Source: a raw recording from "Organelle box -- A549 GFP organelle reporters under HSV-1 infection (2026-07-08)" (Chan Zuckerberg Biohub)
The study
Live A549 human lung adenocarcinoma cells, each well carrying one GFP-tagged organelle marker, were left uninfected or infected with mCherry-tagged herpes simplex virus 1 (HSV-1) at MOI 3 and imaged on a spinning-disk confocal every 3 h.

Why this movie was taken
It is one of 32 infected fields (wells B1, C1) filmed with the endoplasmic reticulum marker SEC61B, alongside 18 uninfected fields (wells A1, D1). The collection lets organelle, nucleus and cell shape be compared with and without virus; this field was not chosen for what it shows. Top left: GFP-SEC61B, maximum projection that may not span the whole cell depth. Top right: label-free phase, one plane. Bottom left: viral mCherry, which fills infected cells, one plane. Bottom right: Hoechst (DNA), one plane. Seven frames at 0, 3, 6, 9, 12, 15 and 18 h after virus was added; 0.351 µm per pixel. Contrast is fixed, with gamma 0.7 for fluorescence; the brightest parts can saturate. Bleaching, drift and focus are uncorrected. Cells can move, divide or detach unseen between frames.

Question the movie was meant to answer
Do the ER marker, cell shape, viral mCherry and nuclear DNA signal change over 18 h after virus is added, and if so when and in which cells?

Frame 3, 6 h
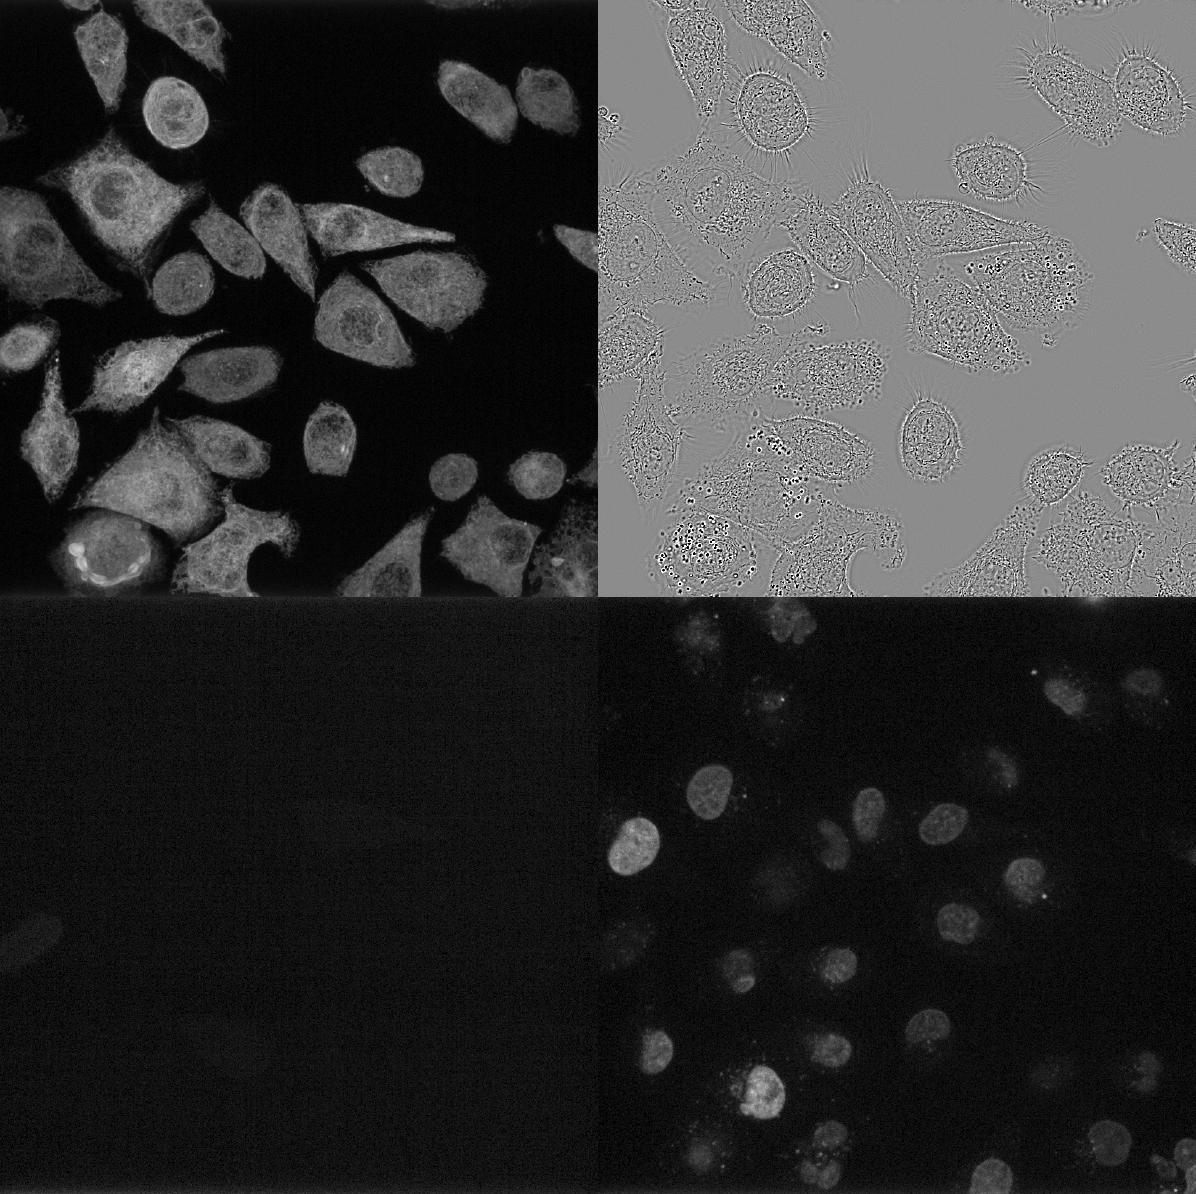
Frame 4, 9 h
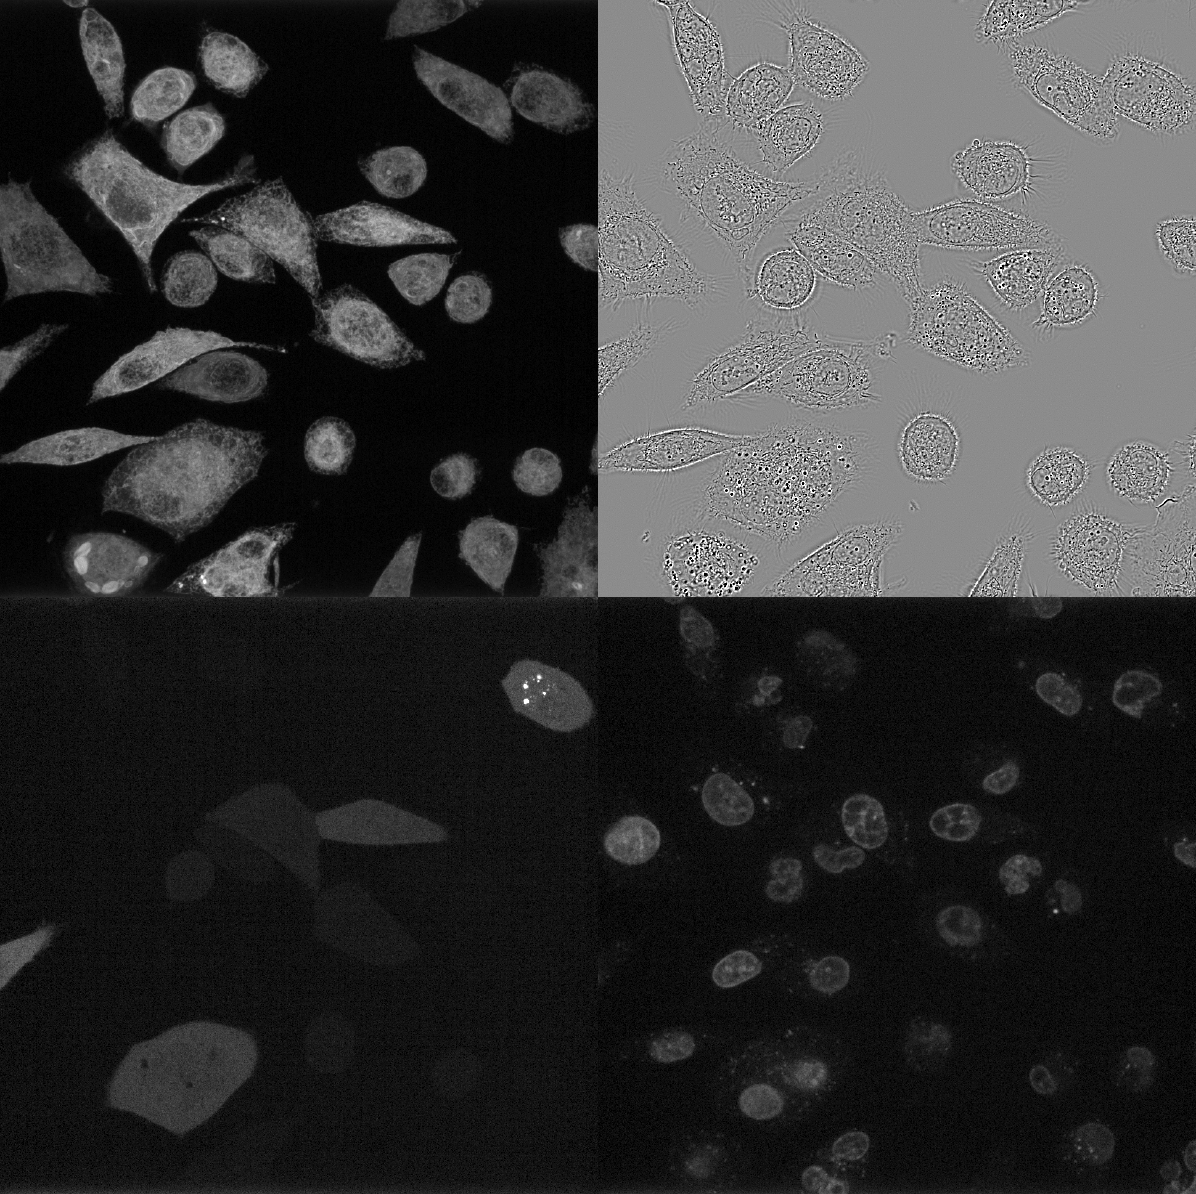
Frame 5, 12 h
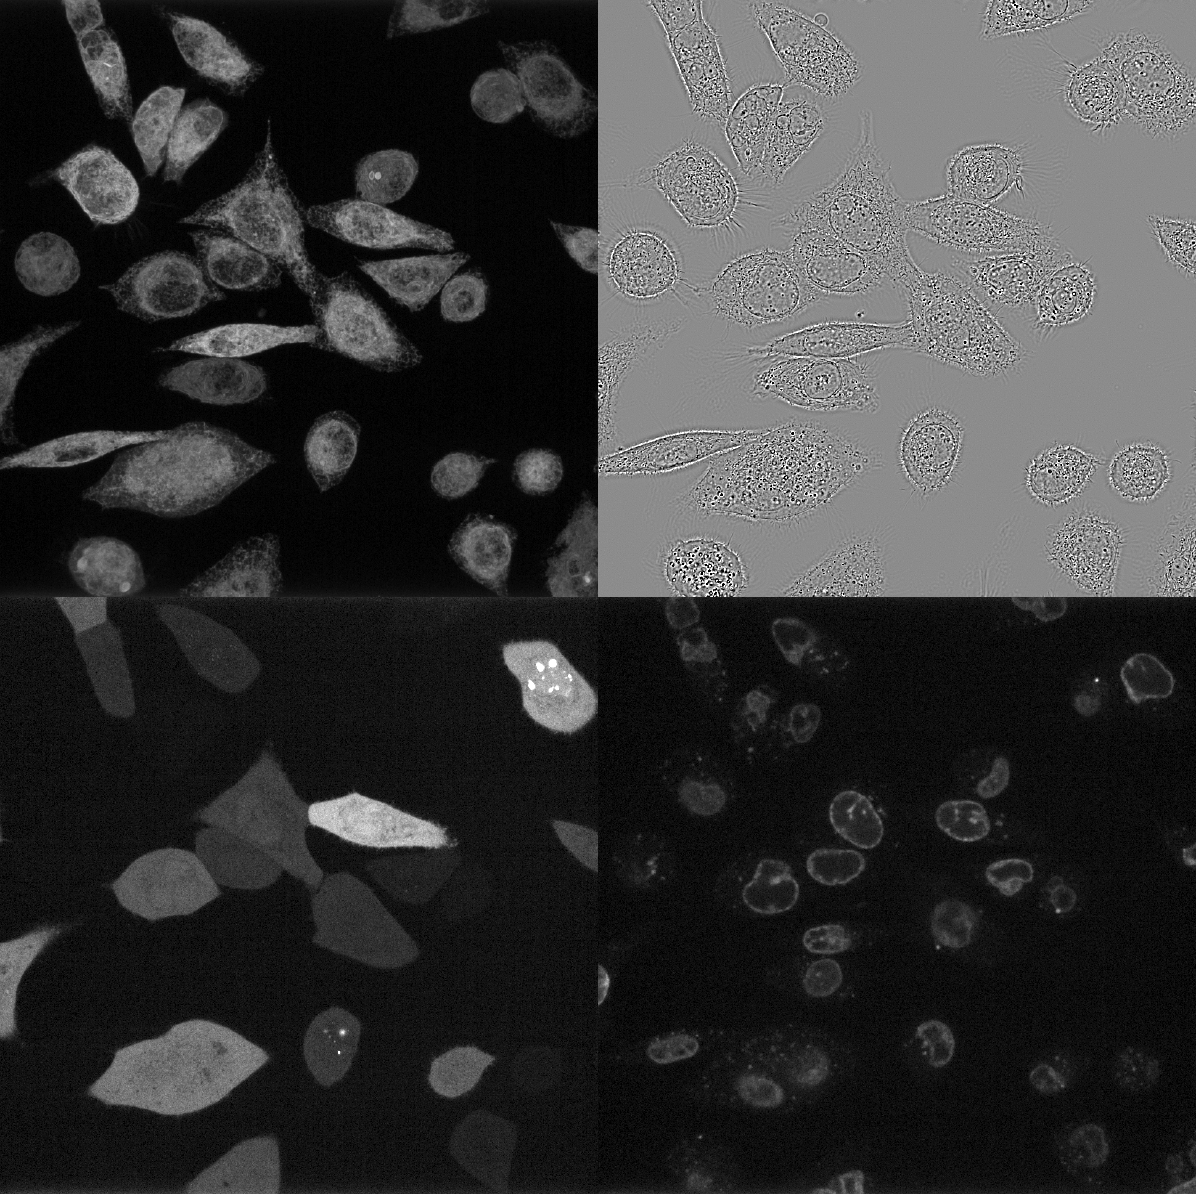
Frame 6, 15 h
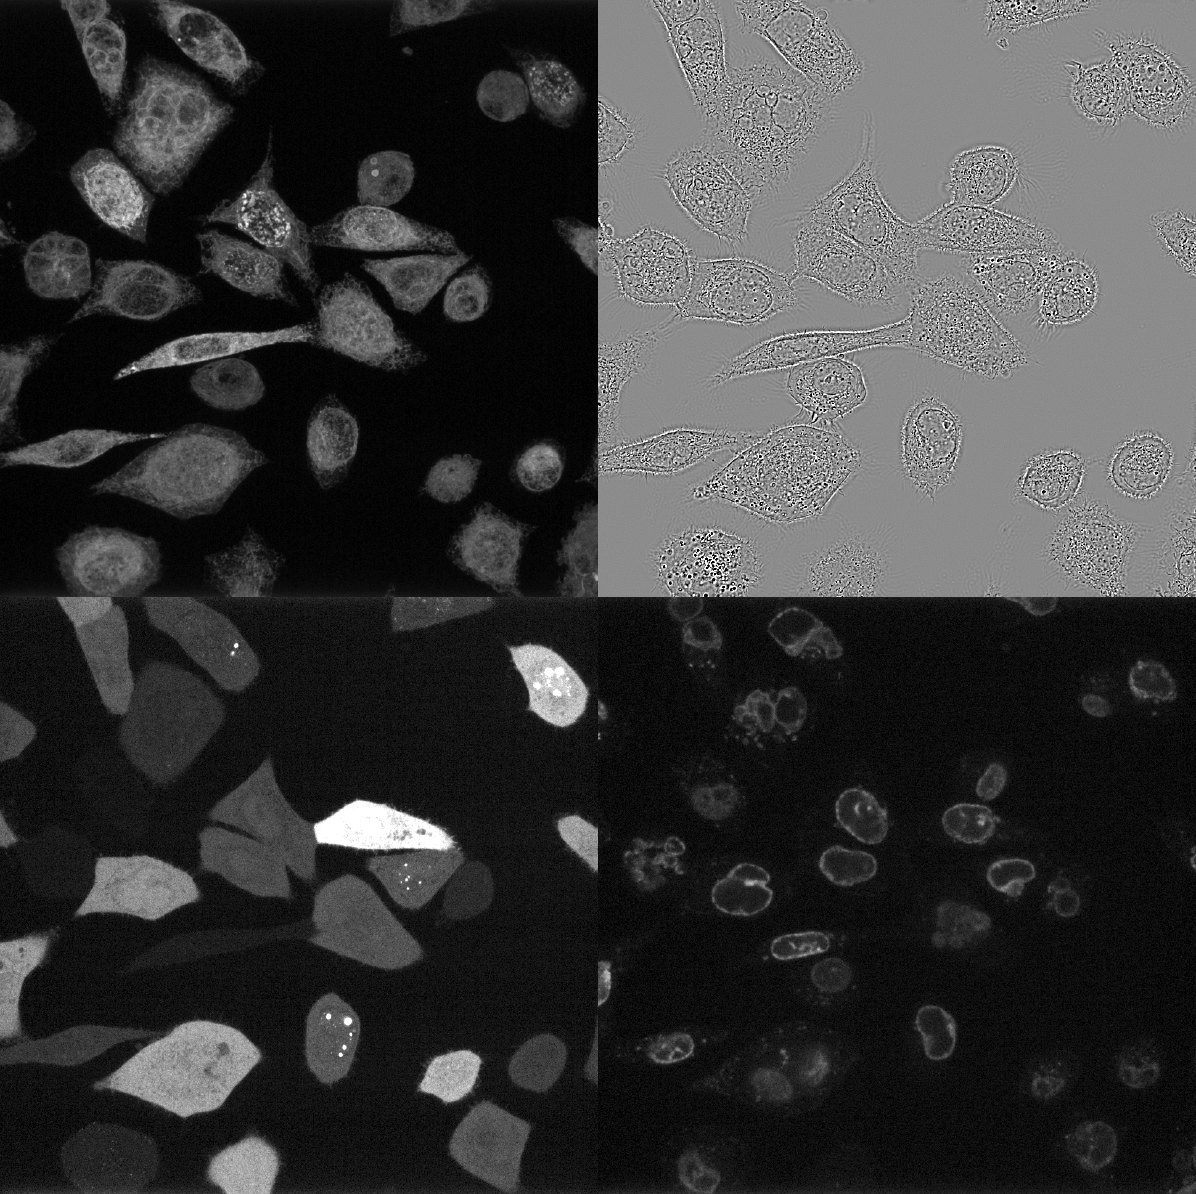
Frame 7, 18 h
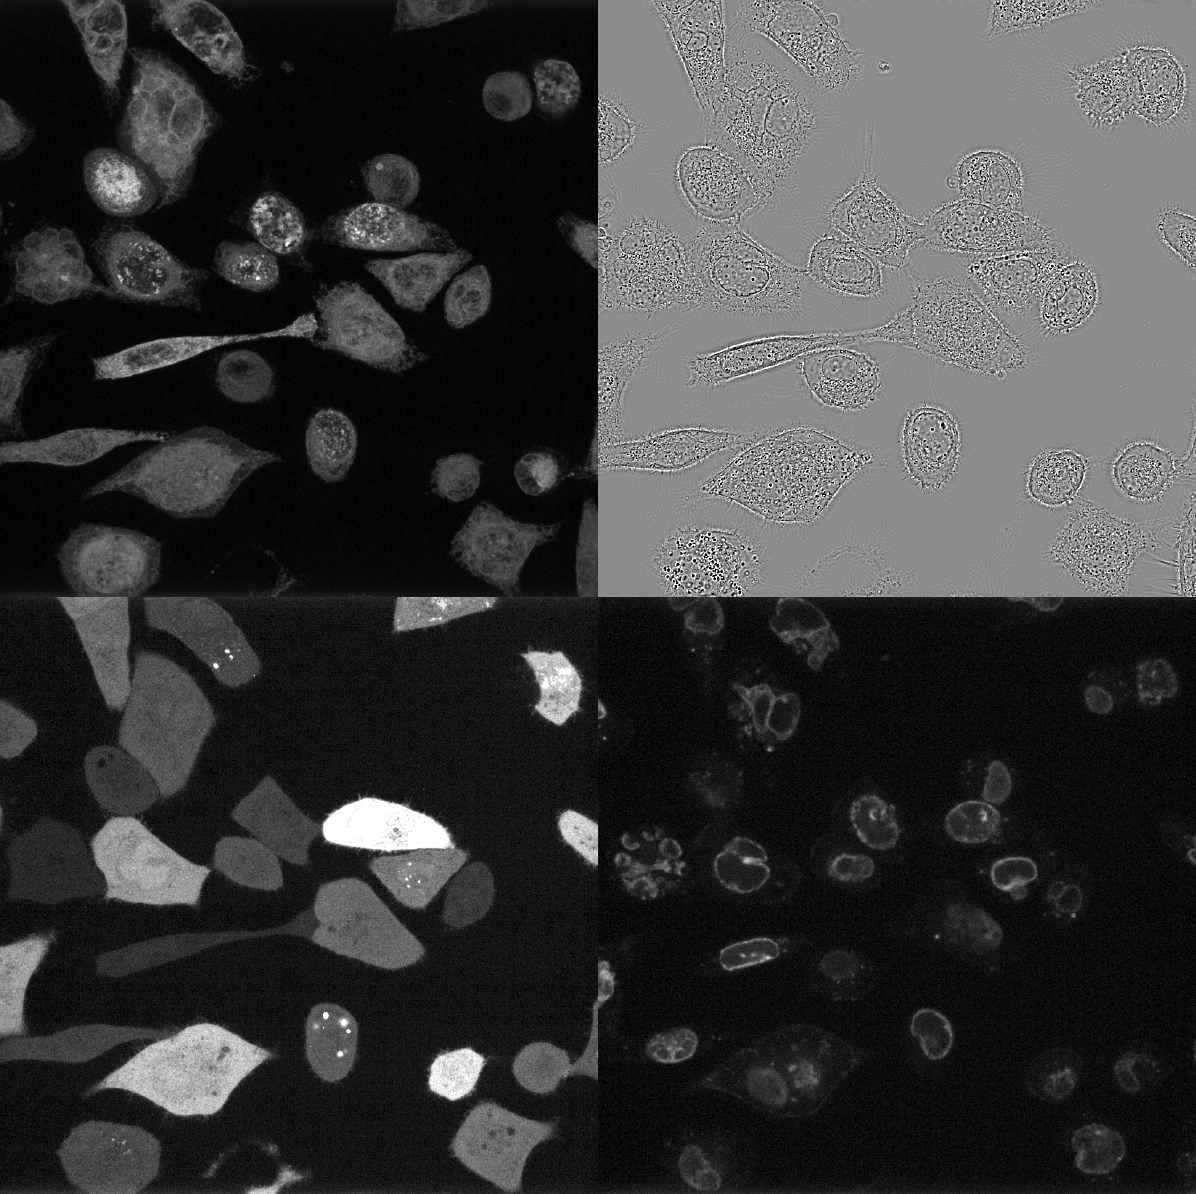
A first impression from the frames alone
A subset of cells builds a few discrete mCherry bodies over the nucleus, apparently independent of total reporter level. Frames: the background says mCherry fills infected cells, yet four cells carry a handful of compact, very bright puncta. They are present in the upper-right cell at 9 h and enlarge by 15 h. They also appear in the much dimmer oval and upper-left cells. The brighter left-central cell and large lower-left cell show none at 12 h. Dose-driven aggregation alone therefore fits poorly. Knowledge: HSV-1 forms nuclear replication compartments and capsid assembly sites. Inference: the reporter may be bound or trapped at such sites, or may aggregate in the nucleus once a particular viral stage is reached. Their composition and exact nuclear position are unproven.

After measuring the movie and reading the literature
Viral reporter forms nuclear dots in some cells
In roughly one in six virus-reporting cells, the red viral reporter that otherwise fills the cell evenly also gathers into a few very bright spots, mostly within the nuclear outline, and how bright the whole cell is did not measurably predict which cells do this.

What cannot be tested comes first: the record does not name the mCherry construct, mCherry is one plane, and no mCherry-only control exists. Cause and composition are therefore open.

What is seen is clear. Most infected cells glow evenly; a minority also build a few compact, very bright bodies. All 4 cells named by the first reader do so. In three the bodies sit inside the Hoechst rim formed as chromatin is pushed outwards, and in the upper-left cell on a fainter nuclear lobe. The oval cell had none at 9 h and a growing set at 12-18 h; enlargement in the upper-right cell is not established.

It repeats in 3 of 3 other infected fields, from two wells, and in 0 of 2 uninfected fields. By the strict count, 10 of 75, 18 of 116 and 25 of 132 cells carried bodies at 12, 15 and 18 h. Spots were mostly nuclear in 17 of 22 scoreable cells at 18 h; 5 were not, and at 12 h enrichment over nuclear area was marginal (p=0.06). Bodies usually persisted (8 of 10, then 14 of 18 cells).

Whole-cell reporter level did not measurably predict bodies. Followed equally from 12 h, 9 of 31 brighter and 12 of 31 dimmer cells became positive. At 12 h positives leaned brighter, within chance, so a moderate dose effect remains possible; a simple threshold does not.

Could the data handling make this? Fixed display saturation flattens the bodies and hides them in very bright cells, but cannot create spots many-fold brighter than a dim cell. The single mCherry plane can miss bodies, so 'negative' cells may hold some and the fraction may be too low. The GFP projection affects only comparison with ER. Size reduction could merge small dots.

The interpretation is partly supported: nuclear and not purely dose-driven, yes; bound at replication or capsid sites, untested. I favour a structural-protein fusion or association in some cells (about 40%), over protein-quality-control inclusions (30%) and stage-dependent aggregation (20%). One cell in C_1_10 with little mCherry of its own gathered surface dots, 2, 5, then 11, suggestive of particles; but it is 1 cell, and other fields have few off-cell dots.

The nearest paper I opened, PMC3432071, shows tagged VP26 making nuclear aggregates in a time-dependent fraction of cells, with labelled particles reaching neighbours. What remains is a live, level-matched count for an unnamed reporter virus in A549. Next: identify the construct, plaque-purify the stock and ask whether one clone gives both cell types, then take mCherry z-stacks with VP5 and Hsc70 staining.

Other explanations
1. Nuclear protein-quality-control inclusions (VICE-like or ordinary aggregates) trapping mCherry or a fusion. For: compact, nuclear, phase-visible in the oval cell; VICE domains hold a misfolded GFP reporter (PMC2752995). Against: VICE domains form at 2-3 h at MOI 10, these appear at 9-18 h; border and off-cell dots are not explained. About 30%.
2. One reporter in all cells, with aggregation set by viral stage. For: cells with spots showed mCherry earlier (13/38 by 9 h against 10/94), though longer follow-up biases this; among 21 cells bright by 9 h and followed to 18 h, 10 became positive, against 21 of 62 bright by 12 h (overlapping groups). Against: 11 of those 21 never scored positive by 18 h, in one plane. About 20%.
3. Lysosomal uptake, debris or dying-cell material. For: cytoplasmic granules in some C1 cells; 5 of 22 positives at 18 h not mostly nuclear; the shrinking upper-right cell. Against: intranuclear bodies in healthy-looking cells. About 8% for nuclear bodies.
4. Whole replication compartments. Against: bodies occupy small parts of Hoechst-dark nuclei. About 2%.
5. Pure dose threshold, bleed-through, noise. Disfavoured by checks, the control fields and persistence.

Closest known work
Nearest: PMC3432071 (opened). HSV-1 with GFP-tagged VP26 forms nuclear aggregates in a fraction of cells rising with time (25% at 6 h, 70% at 10 h with GFP-VP26/gD-mRFP); mRFP-VP26 forms fewer; labelled particles reach neighbouring cells. Same: late nuclear bodies in a fraction of cells, particle-like dots on another cell. Differs: known fusion, Vero cells, fixed; in what I read, no test against whole-cell reporter level. Left as new: only the live, level-matched count for an unnamed mCherry virus in A549.
PMC2752995 (opened): VICE domains sequester misfolded GFP. Differs: early, transfected reporter.
PMC12716837 (passages): eYFP-VP26 puncta in nuclei and between cells; nuclear capsid clusters in two mutants. Differs: known capsid fusion.
PMC12204162 (passages): ribosome biogenesis factors in VICE aggregates; no mCherry reporter in what was read.
PMC7948757 (passages): gC-mCherry is membrane-located, unlike the diffuse signal here.
PMC2913958 (not opened; abstract): VP26 mutation gives nuclear capsid aggregates.

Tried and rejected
First spot detector missed the saturated upper-right cell and hit cell edges (a check gave no output); replaced by a local-ratio detector, with missed saturated cells added by eye. The replacement still misses bodies in very bright cells, which biases against a positive dose effect; this is why a check is given beside a check. A dose threshold was sought and not found. Results against my reading: the 12-h nuclear enrichment alone is p=0.06; at 12 h positives lean brighter (rank 0.629, inside the null); 5 of 22 positives at 18 h are not mostly nuclear; 2 of 10 and 4 of 18 positives were not positive in the next frame; off-cell dots are rare outside C_1_10, and 3 were present at 0 h in B_1_12. Slightly higher nuclear-to-cytoplasmic diffuse mCherry in spot-bearing cells (1.00 against 0.97, p=1.5e-5) is not relied on: cell-frames are repeated and out-of-focus bodies may add signal. Growth of bodies in the upper-right cell is not claimed.
Tests that cannot be run here: construct identity, clonality of the stock, z position, composition, mCherry alone in uninfected cells.

